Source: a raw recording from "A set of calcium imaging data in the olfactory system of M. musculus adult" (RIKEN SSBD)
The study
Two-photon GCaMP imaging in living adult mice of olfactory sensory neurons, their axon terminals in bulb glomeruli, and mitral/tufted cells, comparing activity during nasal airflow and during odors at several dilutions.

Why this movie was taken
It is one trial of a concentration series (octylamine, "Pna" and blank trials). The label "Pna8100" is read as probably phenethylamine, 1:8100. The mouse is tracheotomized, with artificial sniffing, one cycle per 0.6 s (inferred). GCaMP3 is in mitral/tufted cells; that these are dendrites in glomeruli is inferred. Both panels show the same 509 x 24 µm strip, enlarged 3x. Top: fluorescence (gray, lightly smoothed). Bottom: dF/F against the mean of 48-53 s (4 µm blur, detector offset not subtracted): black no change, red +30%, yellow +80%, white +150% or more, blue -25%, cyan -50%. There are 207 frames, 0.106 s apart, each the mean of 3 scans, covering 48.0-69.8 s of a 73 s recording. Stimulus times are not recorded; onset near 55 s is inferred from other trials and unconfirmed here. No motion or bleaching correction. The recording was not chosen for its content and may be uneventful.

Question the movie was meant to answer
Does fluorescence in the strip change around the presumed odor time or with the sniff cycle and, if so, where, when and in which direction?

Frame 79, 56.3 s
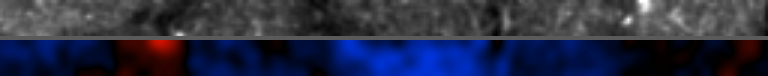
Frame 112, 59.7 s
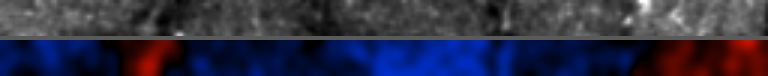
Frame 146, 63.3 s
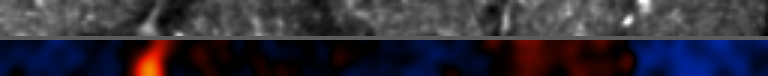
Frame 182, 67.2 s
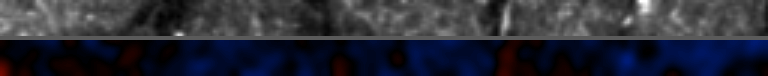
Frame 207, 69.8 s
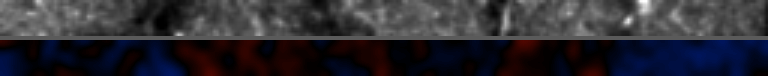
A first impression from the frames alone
A glomerulus that is slightly low during the stimulus switches on at its end and relapses seconds later. Seen: this group is about 5% low during the stimulus window. It starts rising with its neighbour's burst, holds 10-16% above baseline to about 63.2 s, fades by about 64.2 s, and flares again on two sniffs near 65.0 and 65.6 s. The raised stretch ends sharply at both sides. The relapse more than 3 s after the presumed offset is not explained by one valve transient or by GCaMP3 decay. Inference: rebound from inhibition, a slow intraglomerular plateau that restarts on some sniffs, or residual odor reaching a different receptor.

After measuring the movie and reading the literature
A glomerulus brightens just after odor ends
In one trial, a patch of nerve-cell branches in a mouse's smell centre was slightly dim during a weak odor and brightened for two to three seconds as the odor ended; a later, smaller flare is no bigger than one seen without odor.

What could not be tested comes first: there is one trial of this odor, no sensory-terminal imaging and no odor or flow trace. The cause is therefore open.

What is seen is a patch of tufts that acts as one unit (r = 0.97 between halves). It is 3-8% low in all ten sniffs of the presumed odor period. It then exceeds every one of 58 pre-stimulus sniffs from five movies on three sniffs running, reaching +13% at 62.5 s and returning to baseline by 64.3 s. Drift correction leaves both the dip and the rise. Motion, repeated frames and saturation are excluded. Two details of the first reading weaken. The start at 61.3 s is partly a gradient from the bursting neighbour, and the patch stands alone only by about 62.4 s. The dip also begins one sniff before the other glomeruli respond.

The relapse at 65.0 and 65.5 s is confined to the patch but small. Single sniffs fall within the spontaneous range, and the blank reaches an equal two-sniff level at 66.3-66.9 s. Against that, the pair exceeds this trial's own pre-stimulus level: 0.034 against 0.020 raw, 0.053 against 0.028 after drift correction. Its sniff phase equals baseline. Spontaneous flicker is likelier than a restart, but weak residual odor is not excluded.

Why the patch switches on is an inference. It rises as an excited neighbour stops and a suppressed one recovers, which suits release from inhibition or rebound. Yet the suppressed neighbours do not overshoot, and after octylamine 1:8100 the same patch makes a second wave at 62.5-64 s although it had been excited. At the two higher octylamine concentrations it mostly decays slowly. So a distinct post-odor wave appears in two of four odor trials, with different sniff phases, and not in the one blank. Wash-out of odor is nearly as likely as a circuit response. The blank also shows changes during the odor window, so residue or valve effects exist in the rig.

Post-odor activity of mitral/tufted glomeruli, anticorrelated with the odor response and lasting seconds, is in print (PMC13066794), and rebound after inhibition is reported in juxtaglomerular cells (PMC3578271). The source paper was not found. This is a real single-trial case of a known kind, with an undecided cause and a relapse that does not need its own explanation.

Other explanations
1. Residual or changing odor during wash-out, driving a sensitive receptor: about 40%. For: R bursts above plateau at 61.2-61.9 s; T is a strong octylamine responder with a sniff-locked tail at 1:100 and 1:300; after octylamine late T is delayed to 0.22-0.26 s, compatible with late sensory drive; a process at x 130-175 also has a second peak at 63-64 s here and in octylamine 1:8100. It could also explain the relapse. Against: R does not return after 63 s, and the late lag here is close to baseline.
2. Valve or airflow switching alone: about 6%. For: the blank is not silent (M2 falls at 55.4-61.2 s; T rises to about +0.1 per sniff at 56-58 s). Against: no comparable post-offset event in the blank.
3. Light from R bleeding into T: likely for part of the 61.2-61.5 s rise (spatial gradient); about 2% for the main event, when R is near baseline.
4. Intraglomerular plateau restarting on some sniffs: under 5%; not tested directly.
5. Motion, focus or display artefact: under 2%.

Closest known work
Nearest, PMC13066794 (opened): two-photon imaging of mitral/tufted glomerular dendrites in awake Thy1-GCaMP6f mice; OFF responses are anticorrelated with ON responses, last seconds, and the discussion names rebound excitation of glomeruli suppressed during odor. Same: indicator-imaged glomeruli switching on after odor. Differs: awake animals, hundreds of glomeruli, many trials, other odors, no artificial sniffing. Left as new here: only a single-trial example under artificial sniffing, and a hint that the same glomerulus shows a post-odor wave after an odor that excited it.
PMC3578271 (opened): juxtaglomerular OFF cells; 4 of 7 inhibited cells rebound above baseline at odor end. Different cell class.
PMC8127944 (opened): mitral/tufted glomeruli; allows 1 s after the plume for rebound in tufted cells, citing earlier work.
PMC6397952 (opened): some mitral/tufted cells signal concentration decrements.
PMC3610170 (opened): offset responses can follow sniff bursts; here the sniff period is steady at 0.599 s.
PMC11908152 (opened): suppression and non-monotonic concentration responses, relevant to wash-out.
PMC8059884 (opened): glutamate input to mitral/tufted cells can outlast the odor.

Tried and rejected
Gray-panel dF/F gave larger values (T 0.21-0.32 at 61.9-63.1 s) because that display is contrast-fitted; decoded color values were used. Averaging and display: 3-scan averaging and the 4 µm blur soften times and edges but cannot make a two-second rise across about 68 µm; the 0.1 s frames keep single sniffs. The excerpt (48-69.8 s of 73 s) limits the baseline to 11 sniffs and the late period to about 3 s, which weakens the relapse test. Drift correction kept the dip and the rise and enlarged the relapse, which goes against calling it flicker. Spatial test: the earliest rise is partly a gradient from R. One last source search failed, none left.

